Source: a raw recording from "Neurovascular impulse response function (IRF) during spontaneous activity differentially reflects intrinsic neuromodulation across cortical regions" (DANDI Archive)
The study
The authors use widefield imaging through cranial windows over dorsal cortex of awake, head-fixed mice to relate spontaneous neuronal activity, neuromodulator release and haemoglobin changes, while tracking arousal by pupil, whisking and body movement.

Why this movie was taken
One of many resting-state recordings collected to compare these signals across arousal levels; not chosen for what it shows and may be uneventful. Female Thy1-jRGECO1a mouse Thy1_306, implanted cannula, window over one hemisphere, anterior up (may be rotated or mirrored). No stimulus. Left: population neuronal calcium (jRGECO1a). Middle: norepinephrine (GRAB-NE). Right: total haemoglobin (blood volume). Same field in each; brighter is above and darker below that pixel's clip median, so constant brightness is removed. Grey range: calcium -5.8 to +7.2% dF/F, GRAB -3.1 to +3.8% dF/F, haemoglobin -2.6 to +2.7 uM. 181 frames cover 54 s, 0.3 s apart; in the middle and right panels every second frame is interpolated. Fluorescence was corrected for haemoglobin absorption, but vessel artefacts can remain; motion and bleaching were not corrected. Smoothed; single cells not resolved; black is outside the mask. Scale not recorded. Recorded pupil: 35% of eye diameter at the start, lowest 24% at 32-34 s, 29% at the end (recording median 37%).

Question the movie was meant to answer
How do spontaneous calcium, norepinephrine and blood volume vary over time and across cortex, and does their relationship depend on neuromodulation?

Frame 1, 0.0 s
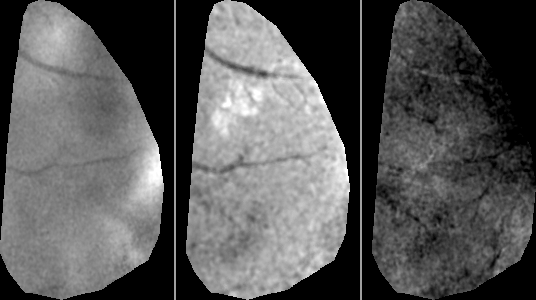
Excitatory neurons, noradrenergic axons and blood vessels share this hemisphere of dorsal cortex. Spiking raises calcium in Thy1 pyramidal neurons, reported by jRGECO1a as a population average. Locus coeruleus axons release norepinephrine, which GRAB-NE detects outside cells. Total haemoglobin tracks blood volume. In other work, local activity dilates arterioles and raises blood volume about a second later, while norepinephrine can constrict them, so arousal may change how calcium maps onto blood. With no stimulus, the experiment follows how these three vary together as arousal drifts.

At the start the mouse is at moderate arousal, its pupil at 35% of eye diameter, close to the recording median. Norepinephrine is above its clip median across nearly all the cortex, while blood volume is below its median almost everywhere, lowest along the anterolateral margin. That opposition fits noradrenergic constriction, but one frame cannot show cause, and bleaching could inflate the early GRAB-NE signal. Neuronal calcium is patchier: one population at the lateral edge is strongly active, probably in lateral sensory cortex, and a weaker one is active anteriorly, while most areas sit near their median. The active lateral patch has no matching rise in blood volume yet. The dark branching lines in the fluorescence follow surface vessels and probably reflect residual haemoglobin absorption or movement rather than low release.

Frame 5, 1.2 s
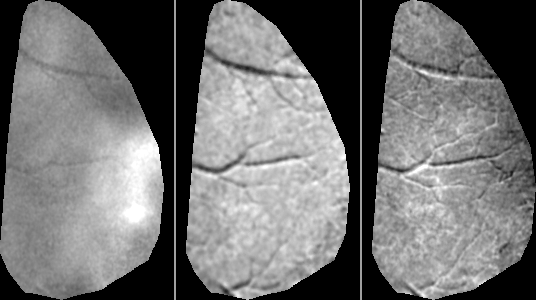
Lateral cortical neurons fire in separate population bursts rather than staying active. Calcium in the first lateral patch falls back by 0.3 s, weak scattered activity follows at 0.6 s, and a new, larger burst recruits the lateral cortex by 0.9-1.2 s, probably through recurrent excitation among sensory areas, while medial cortex stays near its median.

Blood volume meanwhile climbs across the whole hemisphere, from well below its median to about or slightly above it, most clearly posteromedially. The rise starts before the new burst and is not centred on it, so it more likely reflects earlier or brain-wide drive. Norepinephrine stays above its median over most of the cortex, which weakens the simple opposition I suggested at the start. One anteromedial GRAB-NE patch persists to 0.6 s and is gone by 1.2 s; its ragged edges and abrupt loss make local release uncertain. Paired bright and dark vessel edges suggest slight brain movement, so those lines do not establish dilation or constriction.

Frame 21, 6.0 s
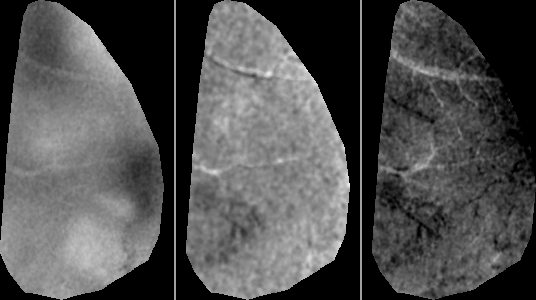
Pyramidal populations take turns firing, with no sustained rise across the hemisphere. The lateral burst peaks again at the margin at 1.8 s, shifts to a posterolateral focus by 2.1 s and is gone by 2.7 s. Lateral neurons then flicker, firing at 3.0, 3.9-4.2 and 5.4 s and falling below their median at 3.6 and 6.0 s, perhaps as recurrent inhibition or reduced input ends each burst. Anterolateral cortex is active at 3.6 and 5.1 s but quiet at 4.5 s, a small posterolateral edge focus flares at 4.8 s, and by 6.0 s a posterior patch, possibly visual cortex, is active.

Blood volume drops hemisphere-wide by 2.1 s, recovers over 3.6-5.1 s and drops again by 6.0 s, without a local rise over the lateral burst. The climb I described earlier was therefore part of a repeating global swing, perhaps vasomotion, breathing or movement.

Norepinephrine drifts toward its median, as expected if arousal is falling, though bleaching could do the same. The anteromedial GRAB-NE patch returns at 2.1-2.7 s, again while blood volume is low, and by 6.0 s a posteromedial dip overlaps low haemoglobin; imperfect blood correction or motion now seems likelier than local release.

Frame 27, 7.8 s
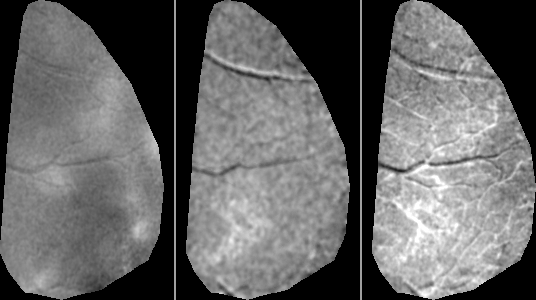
Pyramidal populations keep trading brief bursts. The posterior patch fades by 6.6 s while central and lateral cortex dips below its median; an arc extending anterolaterally appears at 7.2 s, and at 7.5 s a medial population fires strongly, possibly retrosplenial or neighbouring parietal cortex. By 7.8 s that burst has mostly subsided and posterolateral cortex is quiet.

Blood volume reverses from its trough near 6.6 s, recovers partly by 7.2 s and exceeds its median across most of the hemisphere by 7.8 s. This is another global swing, under way before the medial burst peaks, so that burst cannot have started it. The rise is again strongest posteromedially, suggesting a regional vascular trait, although earlier posterior firing could contribute.

GRAB-NE rises broadly by 6.6 s, then returns toward its median. Its posteromedial dip becomes a bright patch matching the haemoglobin pattern, while the anteromedial patch disappears as blood volume rises. This strengthens the case for residual blood or motion contamination, though a small release pulse remains possible.

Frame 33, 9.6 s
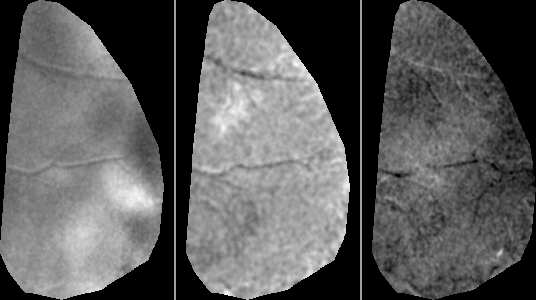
Pyramidal populations now fire in stronger, overlapping bursts, and posterior cortex takes over. A medial focus brightens at 8.4 s and a posterolateral one at 8.7 s. By 9.0 s a broad medial-central population and a separate posterior one, possibly visual, are active. The lateral focus flares at 9.3 s and becomes an oblique band by 9.6 s, while the posterior population stays active and neighbouring anterolateral cortex falls below its median. Recurrent excitation probably sustains these patches.

Blood volume does the opposite, staying high posteromedially at 8.4 s, then dropping hemisphere-wide by 9.0 s and further by 9.6 s. These bursts are too recent for a dilation to show. Troughs recurring every 3-4 s are faster than typical vasomotion (about 0.1 Hz) and far slower than mouse breathing, so body movement is more plausible, unless the sparse sampling aliases the breaths.

GRAB-NE is still flat at 9.0 s and rises broadly only by 9.6 s, after most of the blood fall, so a release pulse cannot have started that fall by constriction. The familiar swap from posteromedial to anteromedial patch again favours imperfect blood correction or motion.

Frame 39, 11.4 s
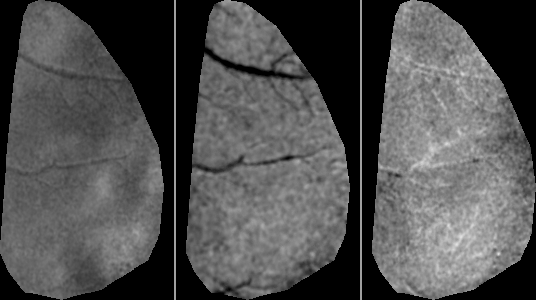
Lateral pyramidal populations fire twice in quick succession and then the bout ends. The lateral focus peaks at 9.9 s, collapses by 10.2 s, and the lateral margin falls well below its median at 10.5 s before the focus fires again at 10.8 s, alongside an anterolateral patch. Posterior cortex stays active until 10.8 s, then dips. By 11.4 s calcium is low over most of the hemisphere. This roughly 1 s alternation resembles the slow synchronous activity of drowsy cortex, probably recurrent excitation followed by inhibition or reduced excitability.

Blood volume begins rising centrally and posteriorly by 10.5 s and stays high through 11.4 s. Its posterior strength and 1-2 s lag after posterior firing fit neurovascular coupling better than earlier swings, though the rise still reaches most of the hemisphere and keeps the 3-4 s rhythm. Thin branches with raised haemoglobin may be dilating arterioles.

GRAB-NE falls to about its median, consistent with waning release, but its opposition to haemoglobin and vessel lines that darken as blood rises keep contamination or motion likely.

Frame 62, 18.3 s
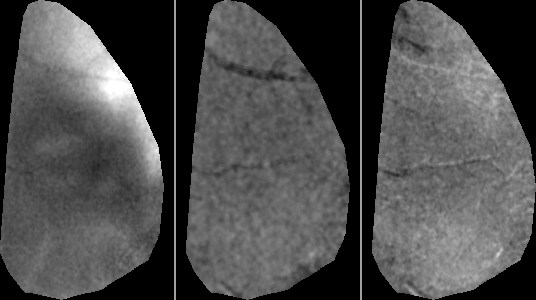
Pyramidal populations now alternate between large regional bursts and silence, with the strongest activity along the lateral edge. At 12.0 s lateral neurons fire while posterior cortex is profoundly silent. A central-anterior population, probably somatomotor, is active at 12.6 s together with a recovering posterior patch. By 13.8 s activity lies in an arc farther laterally, and at 15.0 s lateral and posterolateral cortex fire strongly while anterolateral cortex is deeply quiet. The lateral edge is silent by 15.9 s, active again at 17.1 s, and by 18.3 s an anterolateral band fires as central cortex falls below its median. Recurrent excitation followed by reduced excitability probably drives this switching, as expected while arousal falls.

Blood volume now has a more regional pattern than I described earlier: it falls posteriorly at 12.6-13.2 s after the posterior silence, is raised centrally and anteriorly at 13.8 s, and posterolaterally at 15.9 s, each about 1 s after the matching calcium change. That fits neurovascular coupling, although vessel-edge pairs show that movement contributes.

Norepinephrine flickers opposite to blood at 12.6-13.8 s and drifts below its median by 18.0 s. Its one later rise, about 1% at 16.2 s, comes together with a blood rise and sharply paired vessel edges, so it is probably movement; the bursts probably need no norepinephrine surge.

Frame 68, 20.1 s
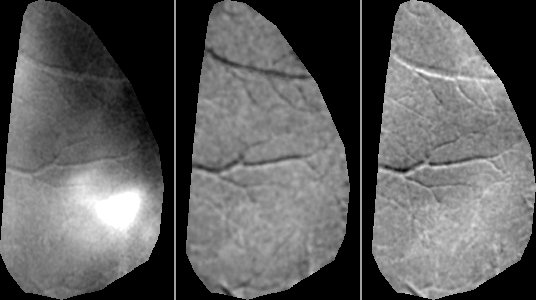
Pyramidal activity shifts from anterolateral to posterolateral cortex over about 2 s. The anterolateral band weakens by 18.6 s as a posterolateral focus flares, and by 18.9 s most lateral cortex is quiet. Separate central, lateral and posterior populations fire by 19.5 s; activity then concentrates posteriorly and, at 20.1 s, in one intense burst where the 18.6 s focus had been, while anterolateral cortex falls below its median. Recurrent excitation probably synchronises this burst, but the scattered foci argue against one smoothly travelling wave.

Blood volume rises at the anterolateral margin by 18.6 s, after that region fired, and stays about 1 uM above its median there through 20.1 s while central cortex is low at first: another plausible neurovascular response, outlasting the brief firing. The new burst has no matching focal rise yet.

GRAB-NE shows no local pulse with the burst, only a slight broad lift. Vessel edges sharpen in all three signals, so the brain probably shifted; this weakens my earlier suggestion that thin high-haemoglobin branches were dilating arterioles.

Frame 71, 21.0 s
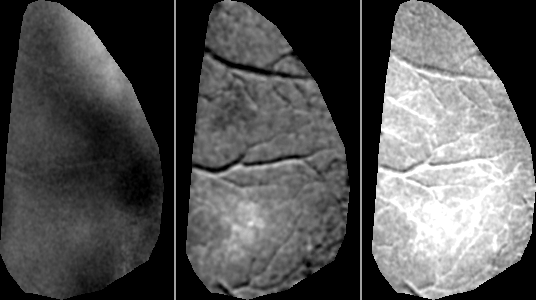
Posterolateral pyramidal neurons end their burst abruptly, the hemisphere falls silent and blood volume surges. The burst shrinks to a remnant by 20.4 s and is gone by 20.7 s. Anterior cortex recovers from its dip at 20.4 s, and by 21.0 s only the anterolateral margin stays active. A lateral band is then deepest below its median, and central and medial cortex are also well below theirs, giving the lowest hemisphere-wide calcium so far, probably through inhibition or reduced excitability after firing.

Blood volume is already rising by 20.4 s and is very high posteriorly at 21.0 s. The lag and the preceding posterior activity fit neurovascular coupling, but the peak lies medial to the burst's core and the rise reaches quiet anteromedial cortex, so shared drive probably contributes. Fine branches now brighten along their length rather than as edge pairs, which partly restores the dilating-arteriole interpretation.

GRAB-NE falls broadly while its posteromedial patch brightens over the haemoglobin peak, so imperfect blood correction remains likelier than focal release.

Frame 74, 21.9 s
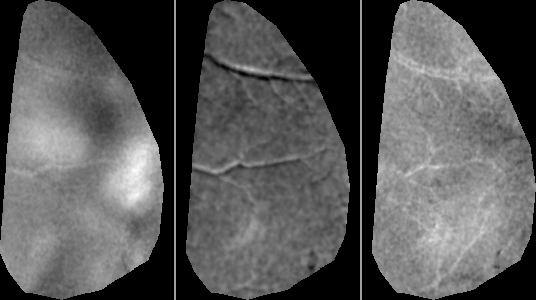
Lateral pyramidal populations restart firing in rapid, separate bursts. A posterolateral crescent flares at 21.3 s, falls silent by 21.6 s while the anterolateral population strengthens and extends along the margin, then a larger lateral burst follows at 21.9 s with a separate central-medial one. Anterolateral cortex is by then quiet. Neurons within each patch probably recruit one another, then become inhibited or less excitable. This 0.6 s on-off-on cycle is faster than the roughly 1 s alternation I described earlier.

Blood volume falls from its 21.0 s peak to near its median across much of the hemisphere by 21.9 s, with a modest posterior excess. A rise and fall this brief is faster than a typical neurovascular response, so breathing or movement probably supplied much of the surge; the residual posterior rise could still be activity-driven. The new bursts are too recent to judge.

GRAB-NE shows no pulse with them. Its posteromedial patch fades with haemoglobin, again favouring imperfect blood correction.

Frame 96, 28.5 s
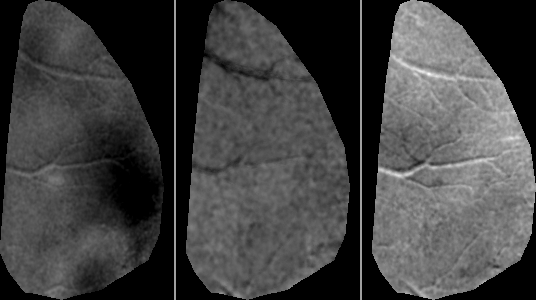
Pyramidal populations now fall into recurring regional patterns, with deeper silences between bursts. At 23.1 and again at 26.4 s, anterior and anterolateral-margin neurons fire while a central-medial population is quiet. At 25.5 and 27.3 s the pattern reverses, with central-lateral or central-medial neurons active and anterolateral cortex low. This repetition suggests fixed connections recruit and suppress the same groups. Posterior cortex goes profoundly silent at 25.2-25.5 s and lateral cortex at 28.5 s, resembling regional down states (withdrawn excitation), as expected in drowsiness, though calcium alone cannot prove them.

Blood volume is broadly raised posteriorly at 24.0 s, then falls there by 26.4-27.3 s, 1-2 s after the posterior silence. At the lateral margin, where neurons had fired at 23.7 and 24.6-25.5 s, it stays raised through 28.2 s instead of falling with the rest. Both fit neurovascular coupling, although vessel edges still show movement.

GRAB-NE reaches its lowest level at 24.0 s, about 1.4% below its median, and has partly recovered by 27.6 s before a small dip. No pulse matches these bursts. Falling release would fit the constricting pupil, and bleaching could add to the fall, but bleaching cannot produce the partial recovery.

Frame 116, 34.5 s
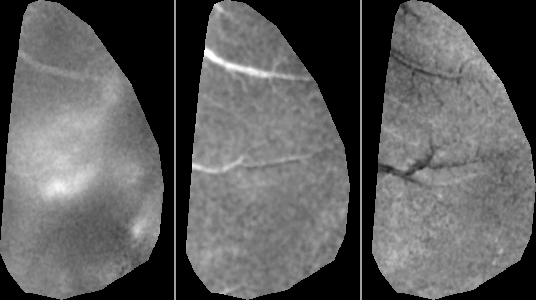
Pyramidal populations in the drowsiest stretch, with the pupil at its 24% minimum around 32-34 s, keep alternating between regional bursts and silence. After the deep lateral silence, anterolateral-margin neurons fire at 28.8 s and a broad posterior and central-lateral population at 29.1 s, but lateral cortex is silent again by 29.7 s. It joins broad central firing at 30.6 s, then falls silent at 31.5-31.8 s, as the anterolateral margin fires intensely, and again at 33.0 s. Central-medial neurons fire at 32.4 s alongside a posterior population, and again, intensely, from 33.9 s through 34.5 s with a posterolateral focus. The anterior pole is active at 33.3 s, between those bursts, so these groups can take turns, probably through fixed connections.

Blood volume dips centrally at 29.4 s, recovers by 30.0-30.6 s and then stays near its median, with only a weak regional response to these bursts. At 34.2 s the large vessels lose haemoglobin along their length, unlike the edge pairs that movement makes.

GRAB-NE returns toward its median by 30.6 s and again by 34.5 s, so it does not simply follow the pupil. Its large vessels switch from dark to bright at 34.2 s, opposite to haemoglobin, as residual blood correction would produce.

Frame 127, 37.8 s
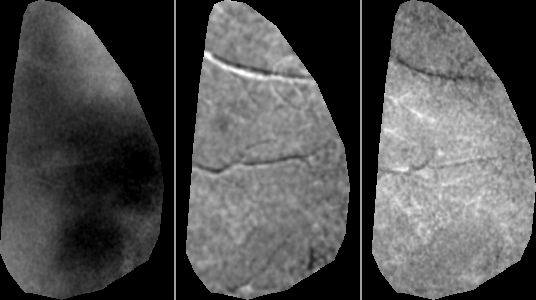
The mouse briefly rouses: over 34-36 s the recorded pupil reopens from 24% to 29% and body movement and whisking increase, yet pyramidal populations keep a rapid regional sequence that ends in the most widespread silence so far. The central-medial burst fades by 35.1 s, the lateral margin fires intensely at 35.7 s and subsides by 36.0 s, then a posterolateral focus flares at 36.6 s. Broad central activity remains at 37.2 s, and a neighbouring site nearer the posterolateral edge bursts strongly at 37.5 s. By 37.8 s lateral and posterior neurons are profoundly quiet, with only the anterolateral margin above its median. A down state, withdrawn recurrent excitation, probably spreads across these areas, so drowsy-like dynamics outlast the pupil minimum.

Blood volume rises centrally at 35.1 s, about 1 s after the central-medial burst, falls hemisphere-wide to a trough at 36.6 s, deepest anterolaterally and posteriorly, then climbs across central and lateral cortex by 37.8 s, 1-2 s after the lateral bursts, while the anterior pole stays lower. Vessel-edge pairs at 37.2 s show movement.

GRAB-NE rises broadly at 34.8 and 36.0 s, before and during the blood fall. In other work fast pupil dilation accompanies phasic noradrenergic axon activity (PMC5105162) and arterioles constrict on waking from sleep (PMC7758068), so arousal-linked constriction is plausible. But equally fast swings appear with a mutant sensor blind to norepinephrine, in another mouse, so these peaks cannot be read as release on their own.

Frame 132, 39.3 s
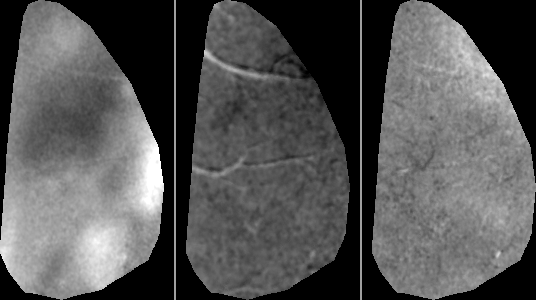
Lateral and posterior pyramidal populations emerge from their deep silence within 0.3 s and, after a second pause, the same groups fire intensely. Central-lateral neurons rebound at 38.1 s while the anterior pole is low. By 38.4 s activity has moved to the anterolateral margin, and at 38.7 s the lateral edge is silent again. At 39.3 s that edge and the posterior patch that was darkest at 37.8 s burst together while central-anterior neurons are low. Neurons recovering from suppression probably re-excite one another, so the down state was a brief phase of local cycling.

Blood volume settles toward its median centrally and posteriorly about 1 s after the silence, and rises along the anterolateral margin by 39.0-39.3 s, after firing there. Both fit neurovascular coupling.

GRAB-NE falls broadly by 39.0 s. Haemoglobin falls too over much of cortex, so simple inverse contamination does not explain all of it; release may have waned. The deepest loss, however, overlies the anterolateral blood rise, and reversing vessel contrast indicates movement.

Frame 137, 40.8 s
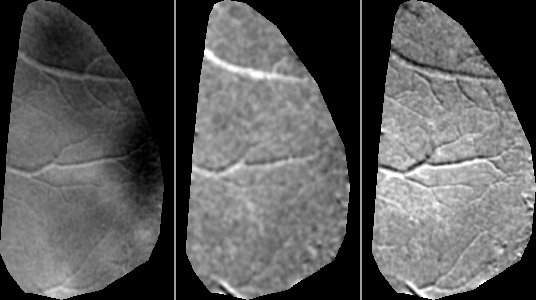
Lateral and posterior pyramidal populations end their joint burst within 0.3-0.6 s, and the lateral edge returns to profound silence. At 39.6 s the posterior patch is already low, while a central-medial population and a separate lateral focus fire and anterior and anterolateral cortex are deeply quiet. By 39.9 s the lateral focus is gone but the central-medial population has broadened and strengthened. A focus at the posterolateral edge flares at 40.2 s and shrinks by 40.8 s, as the lateral margin and anterior pole fall silent. Recurrent excitation followed by withdrawn drive probably still paces this drowsy-like cycling.

Blood volume loses its anterolateral excess and rises across central and posterior cortex by 40.5-40.8 s. Its peak is central-medial, where neurons had fired most about 1 s before, which fits neurovascular coupling; the breadth and the sharpened vessel edges in all three signals also implicate brain movement, perhaps a breath or small body movement.

GRAB-NE recovers to slightly above its median alongside blood, opposing simple constriction. So brief a dip makes the waning release I suggested at 39.3 s less likely than artefact, though a small release with movement is possible.

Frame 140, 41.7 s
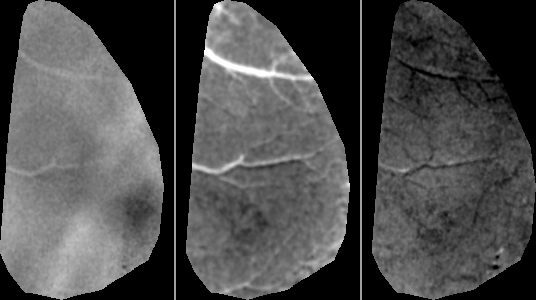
Lateral pyramidal neurons rebound from profound silence into a compact, moderate burst within 0.3 s, again showing how brief these withdrawn-excitation phases are. The burst occupies lateral cortex at 41.1 s beside a small posterolateral focus. By 41.4 s it has contracted to the margin as neighbouring central-lateral neurons fall low, perhaps through inhibition, and by 41.7 s only weak, diffuse activity remains there. A compact posterolateral patch is now quiet. The anterior pole recovers to a modest level by 41.1-41.4 s, while posterior neurons, possibly visual, strengthen into an oblique band.

Blood volume falls across the hemisphere, deepest anteriorly, about 1 s after the anterior silence. That lag fits reduced neurovascular drive, but posterior cortex loses blood volume too despite its activity, so another global swing probably contributes.

GRAB-NE had climbed to its local peak just as this fall began and declines through it, so a constriction after release cannot be excluded. The climb is no larger than fast swings seen with a mutant sensor blind to norepinephrine in another mouse, however. Here the signal persists mainly along large vessels, and its posterior-central dip overlaps low haemoglobin, favouring residual blood artefact over release.

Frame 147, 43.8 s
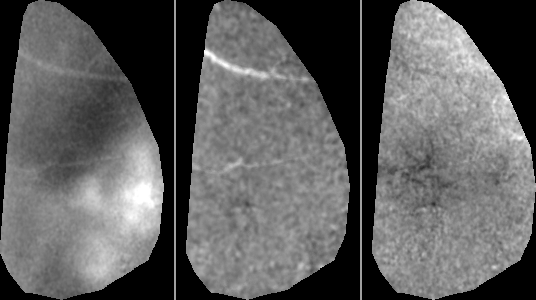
Pyramidal activity passes from lateral cortex to the anterior pole and back, ending in one of the strongest lateral bursts of this drowsy stretch. A lateral focus fires at 42.0 s beside low central cortex and is gone by 42.3 s. The anterior pole then activates through 42.6 s as the lateral margin revives, while posterolateral neurons stay quiet until after 43.5 s. A posterior patch strengthens at 43.5 s, and by 43.8 s lateral, central and posterior foci fire together as central-anterior neurons fall low. The anterior pole and lateral margin are active together at 42.6 and 43.5 s, so they are not simply opposed; shared input or long-range connections could link them.

Blood volume bottoms at 42.0 s, then recovers everywhere, a global swing. By 43.8 s it is highest anteriorly and along the anterolateral margin and low central-medially, about 1-1.5 s after a matching calcium pattern. This regional contrast remains once the movement-like vessel edges of 43.2 s fade, strengthening the case for neurovascular coupling.

GRAB-NE ends near its median without a clear pulse; its posterior-central dip fades as haemoglobin recovers, again suggesting artefact.

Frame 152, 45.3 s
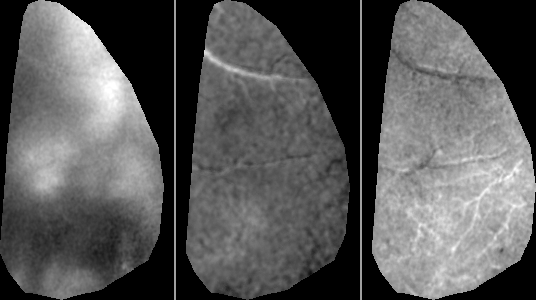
Posterior and lateral pyramidal neurons synchronise in the strongest, most widespread burst so far, then posterior cortex falls profoundly silent within 0.6 s. The lateral burst from 43.8 s subsides by 44.4 s. At 44.7 s most of the hemisphere is active and two foci exceed the display range, sparing the anterolateral pole. By 45.0 s only a small lateral focus remains strong there while the anterolateral margin rebounds, and by 45.3 s that margin and a central-medial population fire. Recurrent excitation followed by a regional down state probably explains this switch.

Blood volume rises posteriorly and laterally by 45.0-45.3 s while its anterior excess fades, about 1-1.5 s after the matching 43.8 s calcium pattern; the 44.7 s burst is probably too recent to be the main cause. Branches fanning from the lateral margin brighten along their length, as dilating arterioles would, but strong vessel-edge pairs at 44.1-44.4 s show brain movement.

GRAB-NE falls broadly, even anteriorly where haemoglobin also falls, so inverse contamination is not the whole explanation. No norepinephrine surge accompanies the burst.

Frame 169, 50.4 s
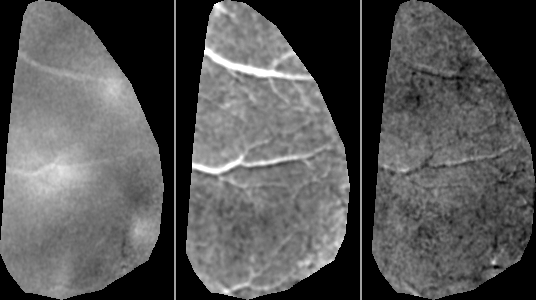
Pyramidal populations keep bursting on a large scale until 48.0 s, then turn to weaker, less synchronous activity, probably as arousal partly recovers, since whisking reaches its highest level of the clip at 48-50 s and body movement rises. The lateral margin is silent beside an active central-lateral focus at 46.2 s and fires intensely at 46.5 s. At 47.7 s most of the hemisphere fires together, strongest posteriorly, the broadest burst since 44.7 s. The lateral margin and anterior pole fire at 48.0 s while anterolateral cortex is silent. From 48.6 s most neurons stay near their median; a focus at the posterolateral edge flickers, brightest at 49.5 s, and central-medial neurons stay active to 50.4 s.

Blood volume rises posteriorly by 45.6 s, about 1 s after the 44.7 s burst, then hemisphere-wide to 46.8 s. A second, larger peak follows the 47.7 s burst by 0.9 s, at 48.6 s, again strongest posteriorly: both fit neurovascular coupling. Its hemisphere-wide fall by 50.4 s could combine reduced neuronal drive with noradrenergic constriction.

GRAB-NE, low until 47.4 s, rises by 48.6 s, dips, then exceeds its median broadly at 50.4 s. Bleaching cannot produce a rise and the arousal makes release plausible, but steps this size also occur with a mutant sensor blind to norepinephrine, in another mouse. Vessel edges at 48.0 s, bright vessels at 50.4 s and a posteromedial ring at 46-49 s keep artefact possible.

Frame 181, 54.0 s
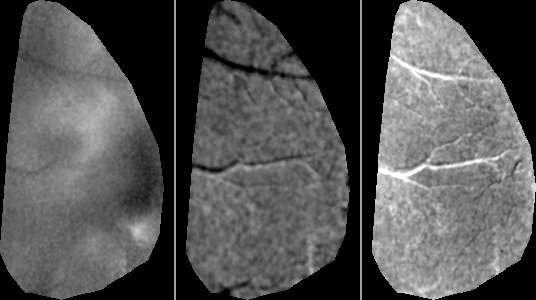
Pyramidal populations return to strong regional switching, so the weaker, less synchronous activity I linked to recovering arousal was only a pause. A faint lateral band at 51.0 s gives way at 51.3 s to silence across nearly the whole hemisphere, deepest posteriorly. A moderate posterolateral burst follows at 51.6 s and a flash at the lateral edge at 51.9 s while posterior cortex stays silent. By 52.2 s silence has moved to central and much of anterior cortex, while posteromedial neurons have recovered. Central-lateral neurons rebound at 52.5 s, but lateral cortex is deeply quiet at 52.8 s. The anterior pole and a thin strip of the lateral margin then fire together at 53.4 s, before an anterolateral arc replaces them as the margin falls silent. Withdrawn recurrent excitation and recovery probably drive this, with the pupil still small (29%).

GRAB-NE is high at 51.6 s while blood is slightly below its median, then declines. Blood falls by 52.2-52.8 s, deepest posteriorly and then centrally, each about 1 s after silence there, so reduced neuronal drive is likely and noradrenergic constriction remains possible. Its hemisphere-wide rise at 54.0 s, however, resembles earlier global swings, and large vessels darken in GRAB-NE as they brighten in haemoglobin, indicating residual blood artefact.

